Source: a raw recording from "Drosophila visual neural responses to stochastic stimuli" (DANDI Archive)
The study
The authors altered ion channel expression in single cell types of the fly motion-detection circuit, to ask how the timing of inputs to the direction-selective T4 (light edge) and T5 (dark edge) neurons bears on speed tuning. Mi1 is one of the excitatory inputs to T4.

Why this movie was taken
It is one of many recordings in the collection, not picked for what it shows, and may be uneventful. By its label it is a genetic control: Mi1 driver, no manipulation. A living female Drosophila was imaged in the optic lobe by two-photon microscopy (930 nm); T4 and T5 carry GCaMP6f, brighter as calcium rises. Left panel: fluorescence, fixed contrast. Right panel: change from baseline (dF/F against each pixel's 25th percentile in the clip; black -53%, white +492%). The session included random gratings, but what was shown when is not stored. The clip is the first 59.69 s (195 frames, about 0.31 s each, 4 raw frames averaged; 13 Hz raw rate taken as correct, though a header says 3 Hz), from 780 of 12762 raw frames. Frames seem already motion-corrected, so jumps and black margins can occur; 12 raw frames with large shifts were moved back. Lightly smoothed; no bleaching correction. Horizontal stripes or uniform flicker are probably stray stimulus light. Scale not recorded; orientation may be rotated or mirrored.

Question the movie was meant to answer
In a control fly, does calcium in T4 and T5 neurons change during a visual stimulus session, and if so where and when?

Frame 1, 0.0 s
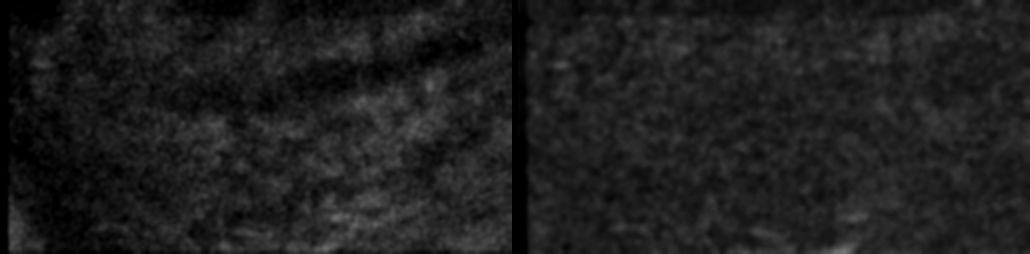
T4 and T5 neurons are the first direction-selective cells in the fly's ON and OFF motion pathways, and here their own GCaMP6f reports calcium. From other work, T4 dendrites in the medulla compare inputs from neighbouring points in visual space, including fast excitation from Mi1, while T5 dendrites do the same for dark edges in the lobula. Each cell responds best to one of four directions and sends its axon to the matching lobula plate layer. Depolarization opens voltage-gated calcium channels, so calcium there tracks the drive passed to downstream wide-field neurons. This fly carries the Mi1 driver without a channel manipulation, so Mi1 timing should be normal, and the recording gives the reference response to gratings.

At this moment most of the T4/T5 population is near rest. The neurites form a dim, grainy neuropil, probably lobula plate terminals, split by an oblique dark gap with little labelled tissue; which layers or dendrites lie on each side cannot be told. Nearly all of it sits close to baseline, without a coherent active band. Only small patches at the lower edge are modestly raised, perhaps a few active terminals, though edge motion or noise could produce them.

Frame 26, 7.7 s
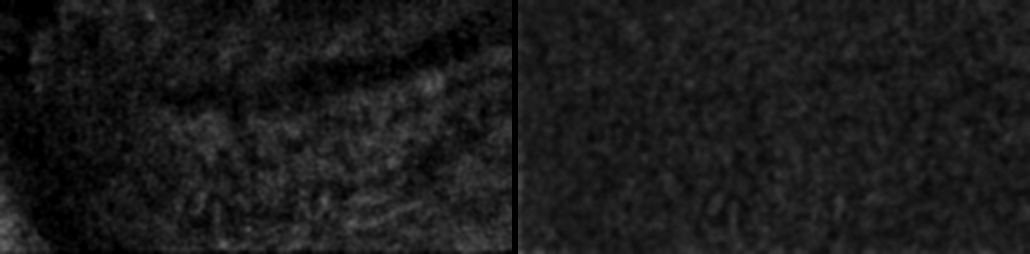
The T4/T5 population stays at rest through these eight seconds: calcium remains near baseline on both sides of the dark gap, and no band or cluster of terminals rises together. In other recordings, a grating moving in a preferred direction strongly raises calcium in the matching lobula plate layer, and GCaMP6f would follow within a few hundred milliseconds. So these neurites were probably receiving little effective motion drive. Stray light outside the tissue settles to a low, flat level after the first two seconds, and other flies in this collection are mostly quiet at the same time, so a static, dark screen is likelier than a moving stimulus that missed this fly's receptive fields.

The raised patches at the lower edge are gone by about 1 s as the tissue shifts slightly, so edge motion now seems likelier than active terminals. A small spot at the far side of the neuropil stays slightly raised until about 2.5 s, then fades, too weak and isolated to call a response. The wavy streaks now in the lower neuropil are probably brain movement during scanning.

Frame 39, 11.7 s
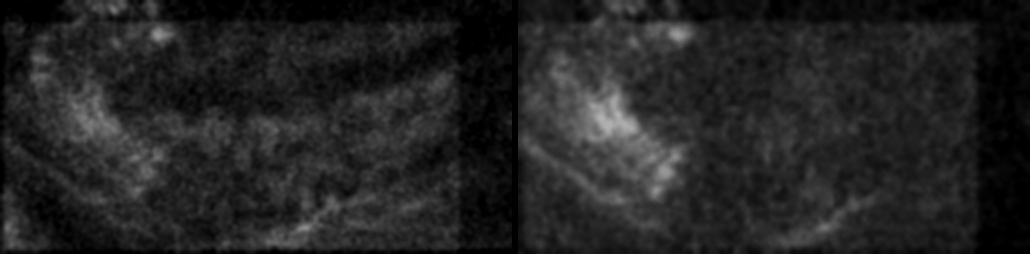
The T4/T5 population leaves rest after about 9 s, and calcium rises in one small territory after another. A thin strand and a spot beside it along the lower edge light up first, by 9.8 s, and the strand dims over the next second. A rounded patch bordering the dark gap follows at 10.5 s and has become two by 11.1 s, while a short row of spots appears at the curved tissue margin at one end. The tissue holds nearly still, and each site brightens while its neighbours stay near baseline, so local depolarization is likelier than movement. T4/T5 terminals are retinotopic, so different cells are probably being driven in turn. Stray light outside the tissue begins to climb at about 9 s, and other flies in this collection become active then too, so a newly started, brightening stimulus is likelier than spontaneous firing.

By 11.4 s a broad band of neurites at the curved margin is about 200-300% above baseline, and it remains bright at 11.7 s. The band appears before the frame is displaced at 11.7 s, so it is a rise in calcium rather than brighter neuropil moving into the plane.

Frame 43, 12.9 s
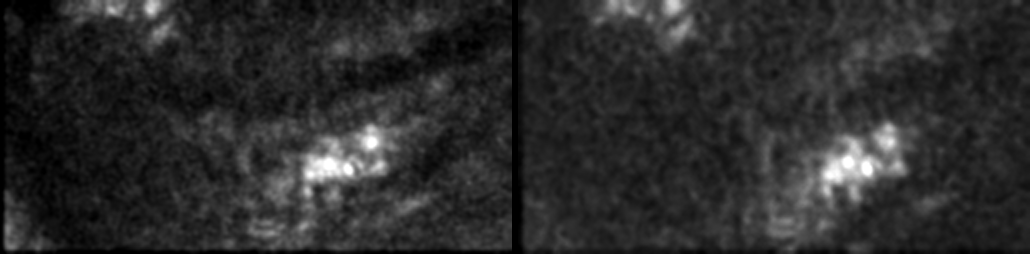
A wave of calcium now sweeps through the T4/T5 neuropil, each group of neurites firing briefly before the next takes over. The band at the curved margin is replaced by a branched patch further along at 12.0 s, then mid-neuropil clusters at 12.3 s, and by 12.9 s the bright terminals lie well beyond the middle. Each territory stays above half its peak for only about 0.6 s, which fits brief drive reported by fast GCaMP6f.

Part of the field is missing at 12.0 and 12.3 s, but the front moves at a steady pace through these frames, and the dark gap and lower strand lie near their old positions by 12.9 s, so tissue drift cannot explain the advance. Retinotopic cells driven in sequence fit best, probably by an edge crossing the fly's view; a full-field grating should excite many columns together. Light outside the tissue has risen since 9 s, as expected if the edge is light. T4 responds to such edges and T5 to dark ones (PMC5582866), so T4 probably carries this wave. A fainter rise across the gap alongside the wave may be a second layer.

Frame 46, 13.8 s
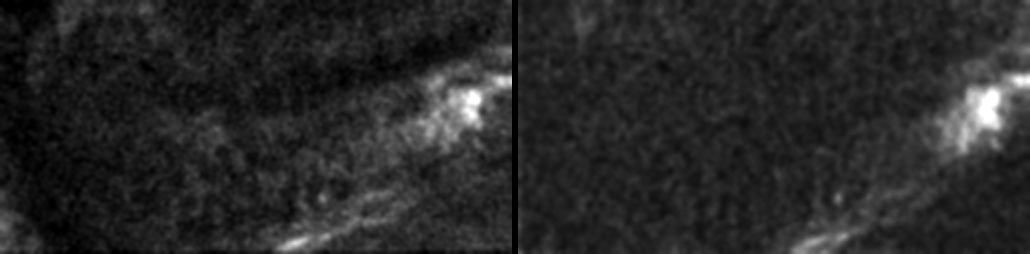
The wave of calcium carries on to the edge of the imaged neuropil, recruiting fresh T4/T5 neurites at its front while those behind recover. The active cluster advances at 13.2, 13.5 and 13.8 s, and the territory that was brightest at 12.9 s is back near baseline by 13.8 s. The dark gap moves far less than the front, so this strengthens the case for retinotopic columns driven in turn, probably by an edge crossing the visual field.

Across the gap, near the end where the wave began, a separate cluster more than 200% above baseline at 12.9 s falls to about 120% by 13.5 s and is mostly gone by 13.8 s. The faint rise alongside the wave fades too, so any second-layer response was brief. The lower strand, which had begun to brighten by 12.6 s, peaks at 13.5 s and is still raised at 13.8 s. Its smooth, fibre-like form suggests axons rather than terminals, and its timing differs from that of nearby neuropil, perhaps because its cells view another part of the scene, though edge motion may contribute.

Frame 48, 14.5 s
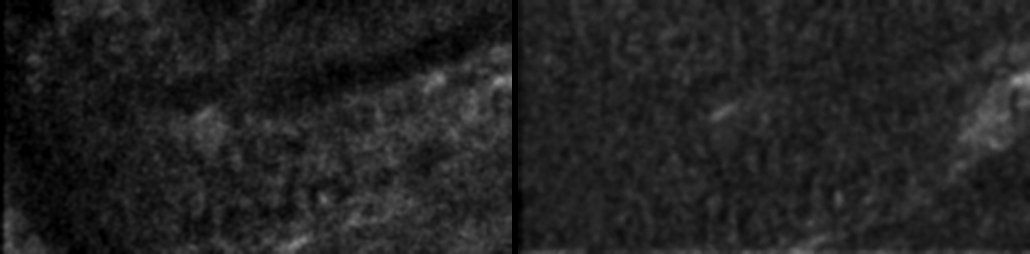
The wave is ending: the last T4/T5 neurites it recruited, at the edge of the imaged neuropil, now recover in place. Their calcium signal has dropped steeply by 14.2 s and is only modestly raised by 14.5 s. This smooth decline over about 0.7 s fits drive ending while calcium is pumped out and GCaMP6f unbinds it. The small spot at the very border stays brightest, as expected if the last cells driven recover last. Stray light outside the tissue stays high as the cells recover, so the screen has probably been left bright by a light edge that has now passed these columns, and T4/T5 respond little to the steady light that follows.

The lower strand also fades, so its rise was transient as well. Its decline alongside the cluster suggests related drive, though it could not show a shared cell source. No new wave has started behind: the rest of the neuropil is near baseline, apart from a short streak bordering the dark gap at 14.5 s. That could be one active neurite, but a single frame with slight tissue movement cannot settle it.

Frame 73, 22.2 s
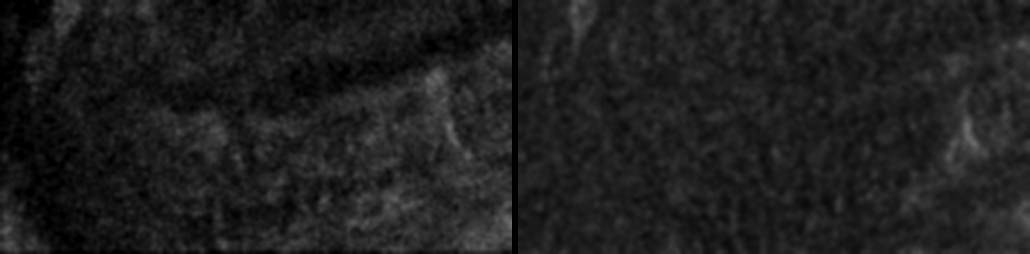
The T4/T5 neurons return to rest after the wave, stay quiet for several seconds, and then a few neurites become active again. In the last territory the wave reached, calcium is only faintly raised at 15.7 and 16.9 s and back at baseline by 18.5 s. This weak tail outlasts the initial steep drop, perhaps from slow calcium clearance or weak residual drive. The streak bordering the dark gap flickers on in single frames, at 15.7 and 16.6 s, when the tissue is shifted slightly sideways, so the edge of the neuropil moving is likelier than a firing neurite.

No coherent activity is visible from 18.5 to 20.9 s while stray light outside the tissue holds a raised, flat level, which fits a static bright screen. From about 21.2 s a thin, forked neurite lights up where the wave ended, and by 22.2 s a small patch rises across the gap at the opposite end. The fork is probably one cell's axon or a few cells' processes. The gap has barely moved, favouring calcium over drift, though slight focus change could contribute. The stray light starts to fall at about the same time, so this is probably the beginning of a response to a darkening stimulus rather than spontaneous firing.

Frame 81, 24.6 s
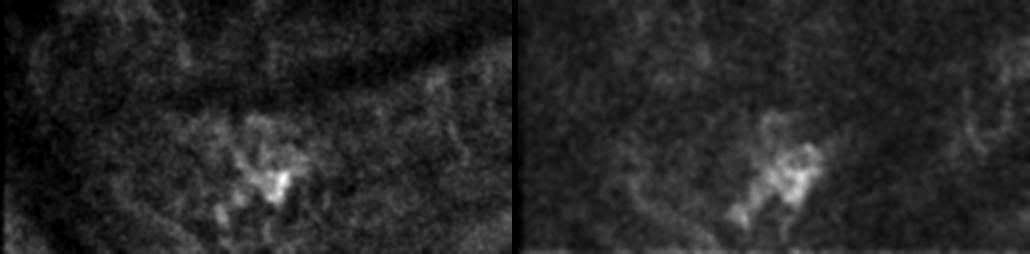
A second wave of calcium is crossing the T4/T5 neuropil, from the same end and in the same direction as the first, about 12 s later. A compact, rounded structure at the border lights up by 23.4 s, perhaps a large varicosity or a cell body. A diffuse band has spread from it by 23.7 s, several clusters further in are active at 24.3 s, and a tight mid-neuropil cluster dominates at 24.6 s while the territory behind falls back. The gap and forked neurite keep nearly the same positions, so tissue drift cannot explain this advance.

The repeated path and pace favour another edge driving retinotopic columns in turn over chance spontaneous firing. This time stray light outside the tissue is falling, so the edge is probably dark and T5 the cell type driven, since T5 responds to brightness decrements (PMC5582866). Clusters across the gap brighten near the starting end from 22.8 s and are fading by 24.6 s, without following the wave beyond that end, so a second layer responds only locally. The fork stays weakly active for over 2 s without spreading, so it is probably not this wave's source.

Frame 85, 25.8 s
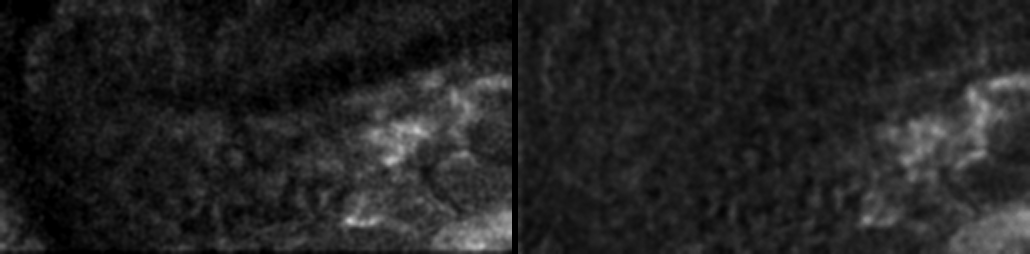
The second wave of calcium reaches the far edge of the imaged neuropil, about two seconds after its first broad band, much like the first wave's crossing. The active T4/T5 cluster steps forward in every frame, is most intense at 25.5 s, and by 25.8 s has dimmed as neurites at the border light up, while mid-neuropil is back at baseline. The dark gap stays nearly in place. The similar pace and path strengthen the case for a repeated edge or bar driving retinotopic columns in turn.

The border neurites now active overlap the earlier forked neurite, so the wave probably recruits some of the same processes.

At the lower edge, a smooth structure brightens from 25.2 s and stays raised. At 25.5 s, thin fibres converge on it from a bright swelling and toward the main cluster. This supports the axon-bundle reading of the lower strand, as does its similarly late rise in the first wave, though one plane cannot prove the connections.

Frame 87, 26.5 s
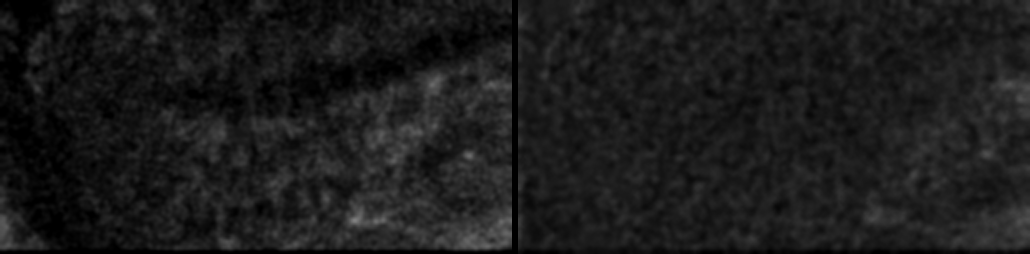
The second wave is ending at the same border as the first, and the T4/T5 neurites recover in the order they were recruited. The main cluster, still strongly active at 25.8 s, is close to baseline by 26.2 s, while calcium stays high in the last-driven border neurites and in a compact spot, perhaps a varicosity. By 26.5 s these are only faintly raised. Drive to the cluster had therefore probably already stopped, leaving calcium extrusion and GCaMP6f unbinding to set the fall. The gap hardly moves, but the rounded outlines near the border blur, so a small focus change may exaggerate the speed.

The lower-edge structure dims more gradually and remains slightly raised, as expected if the possible axon bundle clears calcium more slowly or receives drive for longer. No new front has started behind the wave: the rest of the neuropil is quiet. This matches an edge or bar leaving the imaged columns' view, or a stimulus ending.

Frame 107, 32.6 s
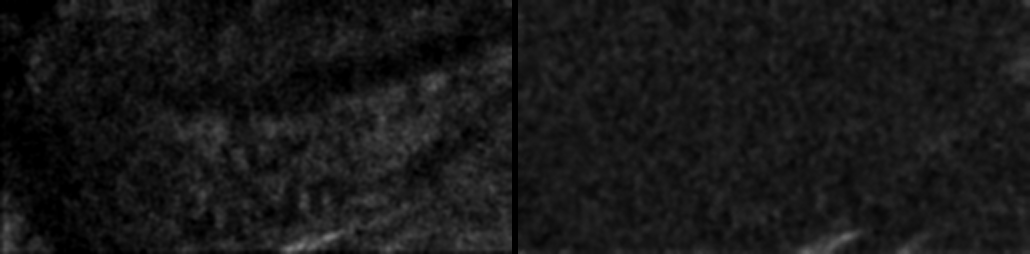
The T4/T5 neurons return to rest after the second wave, and then a few fibres become active on their own. In the last-driven territory a narrow patch bordering the dark gap reaches baseline by 26.8 s, then rises weakly again to about 70% at 27.7 s, lingers until 28.6 s and is gone by 30.5 s. Because calcium had already cleared, this is not a slow tail of the wave; it may be a weak late response there, or a bright resting spot changing focus. The population is then quiet at 30.5 and 31.7 s, while stray light outside the tissue is low and flat, which fits a static dark screen.

At 32.6 s two thin, oblique strands light up at the lower edge while the neuropil above stays near baseline and the gap holds its place. Calcium in a few axons is likely, though fibres moving in at the edge could contribute. A strand there also rose about two seconds before the first wave, so its activity is not simply a late part of each wave, as I suggested earlier. It could be responding to another part of the stimulus, or firing spontaneously.

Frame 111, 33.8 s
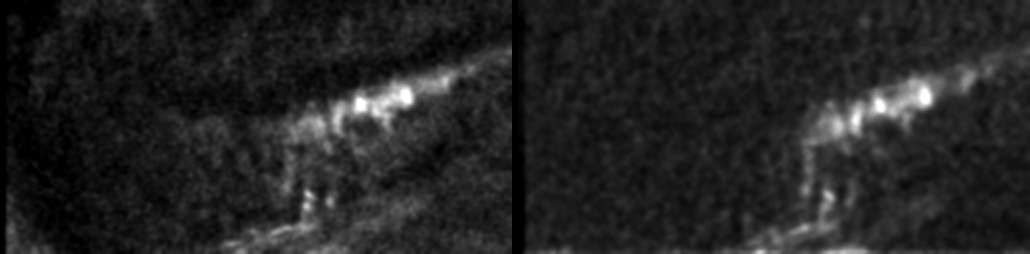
A third wave of calcium sweeps through the T4/T5 neurites about 9 s after the second, and it runs the opposite way, starting at the border where the first two ended. By 32.9 s neurites there are active; they peak at 33.2 s, then the front advances toward mid-neuropil while the territory behind falls back by 33.8 s. Most of the activity hugs the dark gap, in a narrow band about half as far from it as the terminals that carried the earlier waves. The gap moves far less than the front, favouring sequential drive over drift. T4/T5 cells with opposite preferred directions end in different lobula plate layers (PMC7069908), so reversed motion has probably engaged the opponent layer. Stray light outside the tissue is rising again, which points to a light edge and T4. The tissue across the gap stays quiet.

The lower fibres join in. Two or three spots, perhaps varicosities, appear in the lower neuropil at 33.2 s, and by 33.5 s a smooth, bent fibre links them to the lower strand. By 33.8 s a thin process descends from the band's front toward them. This strengthens the reading of axons branching from the strand into the neuropil, although continuity is unproven. The strand's rise at 32.6 s was probably an early part of this response.

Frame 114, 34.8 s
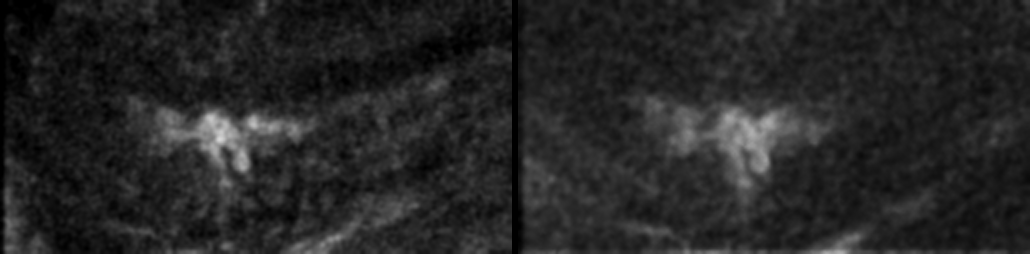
The third wave keeps recruiting T4/T5 neurites along the dark gap, moving from the border where it began into mid-neuropil. A compact pair of swellings is most active at 34.2 s, and by 34.5 s a larger branched cluster ahead of it has taken over, with calcium at or above the top of the measured range, while the band behind fades toward baseline. By 34.8 s this cluster has lost about two fifths of its signal or more and the neurites just ahead are modestly raised, as expected while the front passes from one group of columns to the next. Its looped outline stays in place, so sideways drift is not the cause, though a small focus change could exaggerate so fast a drop.

The lower fibres change with the front. The spots and bent fibre fade by 34.2 s; at 34.5 s a thin process descends from the new cluster, and a separate smooth fibre flares at the lower edge farther along the wave's path, fading by 34.8 s. This fits different axons feeding successive retinotopic positions, although movement at the edge could contribute to that flare. Tissue across the gap remains near baseline, again favouring one responding layer.

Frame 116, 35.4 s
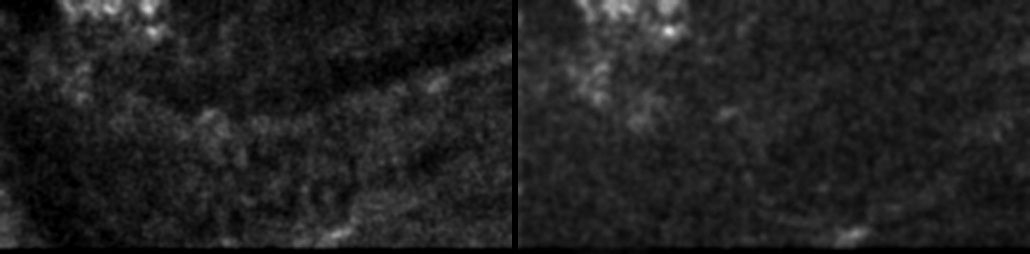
The third wave reaches the curved margin where the first two began: calcium passes on to T4/T5 neurites beyond mid-neuropil. By 35.1 s the modestly raised patch ahead of the mid-neuropil cluster has become the dominant group, and a looped outline closer to the margin joins it. By 35.4 s both are only weakly raised, while a row of compact spots, perhaps large varicosities, is bright at the tissue margin. Mid-neuropil landmarks shift only slightly, so sequential drive of retinotopic columns still explains the advance best. The loss of more than half the signal in about 0.3 s is fast for GCaMP6f, so a small focus change may exaggerate it.

Two marginal spots were already bright at 35.1 s, alongside the main cluster. They could belong to the curving end of the same layer or to tissue across the gap, so a single responding layer is less certain here. The lower-edge fibre fades to a short raised segment, perhaps axons recovering more slowly.

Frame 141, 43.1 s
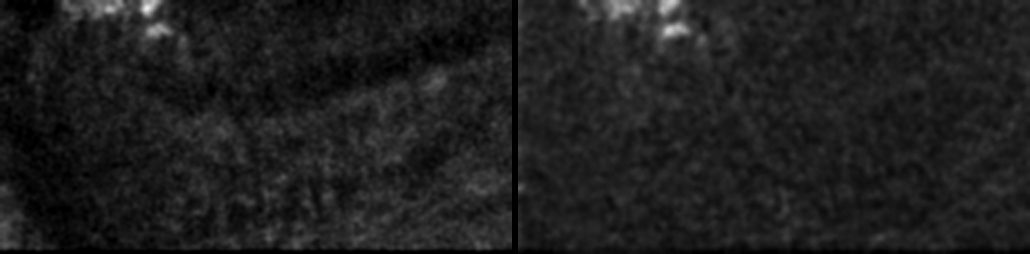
The third wave is over and the T4/T5 terminals of the main layer recover, but marginal cells and lower fibres stay active. The marginal spots across the gap, which rose as the wave arrived, remain about 130-230% above baseline until 37.5 s, dip, flare again at 38.5-38.8 s and are near baseline by 39.4 s. The main neuropil is near baseline by 36.6 s, yet a continuous strand is raised from the lower edge toward a patch at the border where this wave started. It dims by 38.2 s and leaves a faint remnant at 39.4 s. These late responses fit cells that view parts of the scene the edge reaches after the main columns, though spontaneous activity is possible.

At 37.8 s a few neurites across the gap rise briefly. The population then stays quiet through 41.8 s while stray light outside the tissue holds a raised, flat level, so the screen is probably bright and static.

At 43.1 s the marginal spots light up again while the main neuropil stays quiet, so they can be active without a wave. Earlier quiet frames with a similar tissue shift left this margin dim, so calcium in a separate set of cells is likelier than tissue moving into view.

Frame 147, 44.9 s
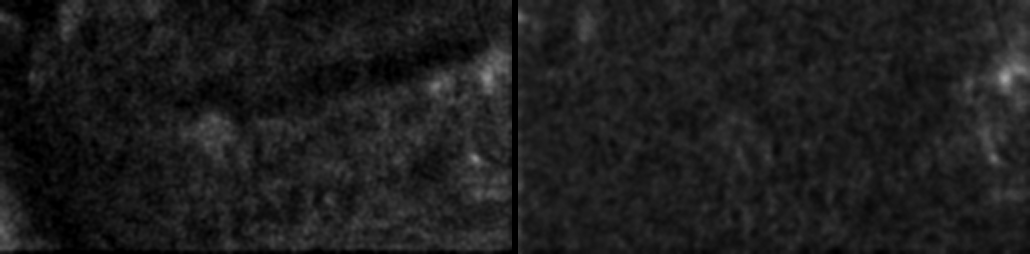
The T4/T5 neurons at the border where the third wave began become active again, probably beginning a fourth wave. By 44.9 s a compact spot bordering the dark gap is strongly raised, and a thin process or row of fine neurites descends from it. This territory was at baseline one frame earlier and the gap holds roughly its place, so abrupt drive is likelier than drift. The onset comes about 12 s after the third wave's, the same delay as between the first and second, again suggesting repeated stimulation, but only an advance into neighbouring columns would confirm a wave.

The marginal cells recover first. Their activity moves from the inner spots to an outer, branched neurite by 43.7 s, then fades over about a second while the gap barely moves. That graded, ordered change supports real calcium over tissue moving into focus.

In between, a rounded mid-neuropil patch rises weakly to 44.6 s and falls by 44.9 s. It is isolated, perhaps a few terminals, though slight focus change could contribute.

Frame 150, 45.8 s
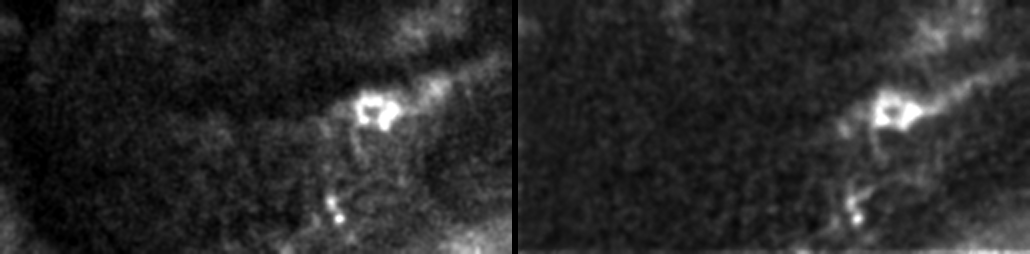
A fourth wave of calcium is now under way: T4/T5 neurites bordering the dark gap are recruited from the same border as in the third wave, confirming the onset suspected at 44.9 s, so this wave too runs opposite to the first two. Separate clusters light up at 45.2 s and merge into a band at 45.5 s. By 45.8 s the strongest activity lies further in, in a ring-like cluster, while the band behind fades. The gap stays roughly in place, again favouring sequential drive of retinotopic columns. The active terminals lie as close to the gap as in the third wave, so the same layer is probably responding to the same direction. The ring may be terminals around an unlabelled process, though that is a guess.

Small spots in the lower neuropil advance too: one group peaks at 45.5 s, then a pair further along takes over, with thin processes rising toward the band. This supports different axons feeding successive positions. A broad patch at the lower edge stays raised, perhaps the axon bundle.

Across the gap, a diffuse cluster peaks at 45.8 s, slightly behind the front. Unlike most of the third wave, this one probably engages a second layer.

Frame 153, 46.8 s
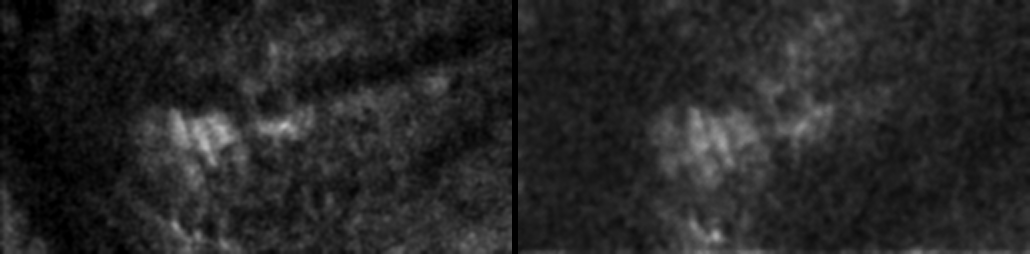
The fourth wave passes mid-neuropil, with T4/T5 neurites recruited ahead as those behind recover. The ring-like cluster is joined by a second, smaller loop further along at 46.2 s. By 46.5 s activity has spread into a weaker, more diffuse band along the gap, and by 46.8 s a broad cluster beyond the middle dominates while the ring's position is near baseline. The blurred outlines at 46.5 s suggest that slight movement or focus change adds to the drop in intensity. The streaks in the new cluster could be parallel neurites or scan distortion. Stray light outside the tissue is now falling, as it did during the second wave, so the edge is probably dark and the responding cells mainly T5.

Across the gap, the fainter activity also moves away from the starting end, reaching mid-neuropil by 46.8 s and trailing the main front by about 0.3 s. This strengthens the case for a second layer driven in similar retinotopic order.

Below, the paired spots fade as a bent fibre lights further along at 46.5 s, then short oblique processes beyond it at 46.8 s, again fitting different axons feeding successive positions. The lower-edge patch fades by 46.5 s.

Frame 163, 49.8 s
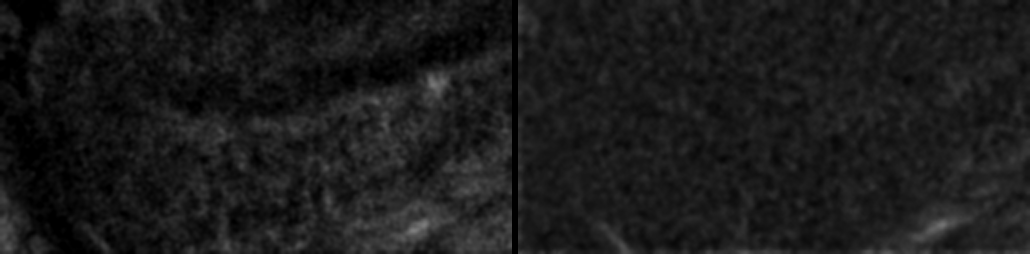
The fourth wave ends, and T4/T5 terminals return to rest while some lower fibres stay active. In the main layer, the dominant cluster brightens once more and shifts a little further along at 47.1 s, to about 350% above baseline, then is only a weak patch by 47.4 s, almost gone by 47.7 s and at baseline by 48.3 s. Every frame here shows no strong group beyond it, so in this layer the wave stops short of the curved margin that the third wave reached, perhaps because the cells there were driven less.

Across the gap, the fainter activity continues to the far edge by 47.7 s, then vanishes by 48.3 s. This completes a parallel, slightly later crossing and supports a second retinotopic layer.

Below, oblique fibres ahead of the earlier spots light up at 47.4 s, and one stays weakly raised through 49.8 s. A smooth fibre at the border where this wave began is raised by 48.0 s, broadens and is bright again at 49.8 s while the nearby neuropil is quiet. Axons in the bundle are probably being driven separately, although shifting tissue at the edge contributes. Stray light is still falling until about 51 s, so the edge may be crossing parts of the scene that these fibres view.

